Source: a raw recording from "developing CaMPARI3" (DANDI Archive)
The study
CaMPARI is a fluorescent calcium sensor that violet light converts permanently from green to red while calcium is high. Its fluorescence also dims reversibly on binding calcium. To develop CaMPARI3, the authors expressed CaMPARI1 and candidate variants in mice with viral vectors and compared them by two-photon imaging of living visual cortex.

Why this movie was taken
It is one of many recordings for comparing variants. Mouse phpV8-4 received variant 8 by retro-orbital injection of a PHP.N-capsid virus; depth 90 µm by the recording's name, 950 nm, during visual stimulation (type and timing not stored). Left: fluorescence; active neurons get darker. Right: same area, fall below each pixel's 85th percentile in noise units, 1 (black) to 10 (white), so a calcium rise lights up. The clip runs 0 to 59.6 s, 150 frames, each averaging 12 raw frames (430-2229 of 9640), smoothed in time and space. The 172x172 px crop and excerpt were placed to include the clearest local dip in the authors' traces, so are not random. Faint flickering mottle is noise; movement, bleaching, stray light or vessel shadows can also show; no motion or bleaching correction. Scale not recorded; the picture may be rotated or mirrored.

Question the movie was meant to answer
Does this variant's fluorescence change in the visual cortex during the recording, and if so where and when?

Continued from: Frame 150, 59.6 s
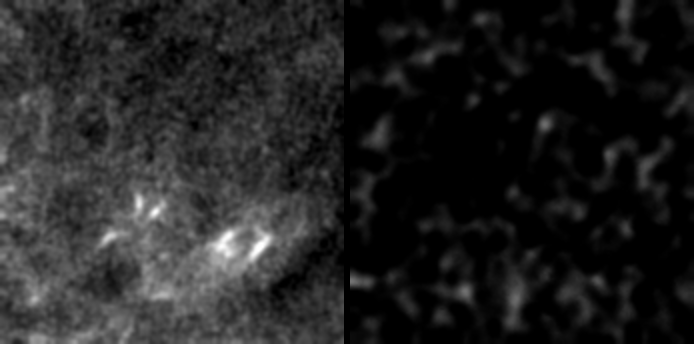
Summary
Superficial visual cortex neurons make variant 8, which dims when calcium from spiking or synaptic input binds it and recovers as pumps and exchangers clear the calcium. The field loses about 2% of its light in the first 10 s. It then dims and recovers by 1–2% several times, most clearly at 9–11, 16–18, 39–40, and 47–51 s. The sensor-poor dark zone shares in most of these falls, so blood absorption or stray light is as likely a cause as shared neuropil calcium.

The best candidate calcium rise is in the one ring-shaped cell, probably a soma with a sensor-poor nucleus. It dims from about 20 s, reaches about 6% as a whole and 8% on its side away from the dark zone at 23.6 s, and recovers by about 25.6 s. Neuropil toward the dark zone stays dim until about 34 s. The same side dims again at 40.8–42.4 s and around 57 s. Compact dips at the inner margin of its other side, near 38.8, 48.8 and 52–54 s, each last about 1–3 s. A neuropil spot by a curved process dims by 7–9% at 49.6 and 54.4 s. A streak is dimming as the clip ends.

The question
This movie answers the question partly. Fluorescence does change: the clearest case is the ring-shaped cell at 22–25 s (frame 23.6 s), deeper than in any of about 300 other spots of the same size, then its side away from the dark zone at 40.8 and 57.2 s, against the nearly dip-free map at 0.0 s. At these three times the cell fades with little measurable sideways shift or blur, so simple movement is a poor explanation. Its size is not far below the median visual response of CaMPARI1 in other mice, about 10% (PMC9871923). Whether it reports calcium is still not established: depth was not tracked, and GFP, which does not report activity, can also dim in visual cortex when gratings appear (PMC12119086). Without stimulus times, the dips cannot be tied to vision, and weak signals cannot separate poor sensor response from quiet neurons. The crop was chosen for its clearest dip, so typical performance cannot be judged from it.

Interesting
1. The dips at 23.6, 40.8 and 57.2 s all favour the cell's side away from the dark zone. Repeated calcium entry into part of the soma or an overlapping process could explain this, as could small depth changes. Some recoveries are faster than purified CaMPARI1's release half-time of about 2.4 s (PMC6202339), so variant 8 would have to be quicker. Confidence in calcium is moderate for 23.6 s and low for the others. Multi-plane imaging with a calcium-insensitive marker and variant 8's measured release rate would decide.

2. Weak dips cover more of the field after about 47 s than at the start. Steady bleaching alone does not fit, because most of the loss comes in the first 10 s and the field brightens again near 34, 46, 52 and 59 s. Changes in blood volume or shared neuropil calcium could both wax and wane like this. A vessel dye, a calcium-insensitive marker and recordings with activity blocked would separate them.

3. Dark rounded patches sit within labelled neuropil. They could be neurons the virus missed, glia, sensor-poor nuclei or vessels; my confidence in any one is low. A vessel dye, a depth stack and later staining for neurons and glia would identify them and show how evenly the sensor is expressed.

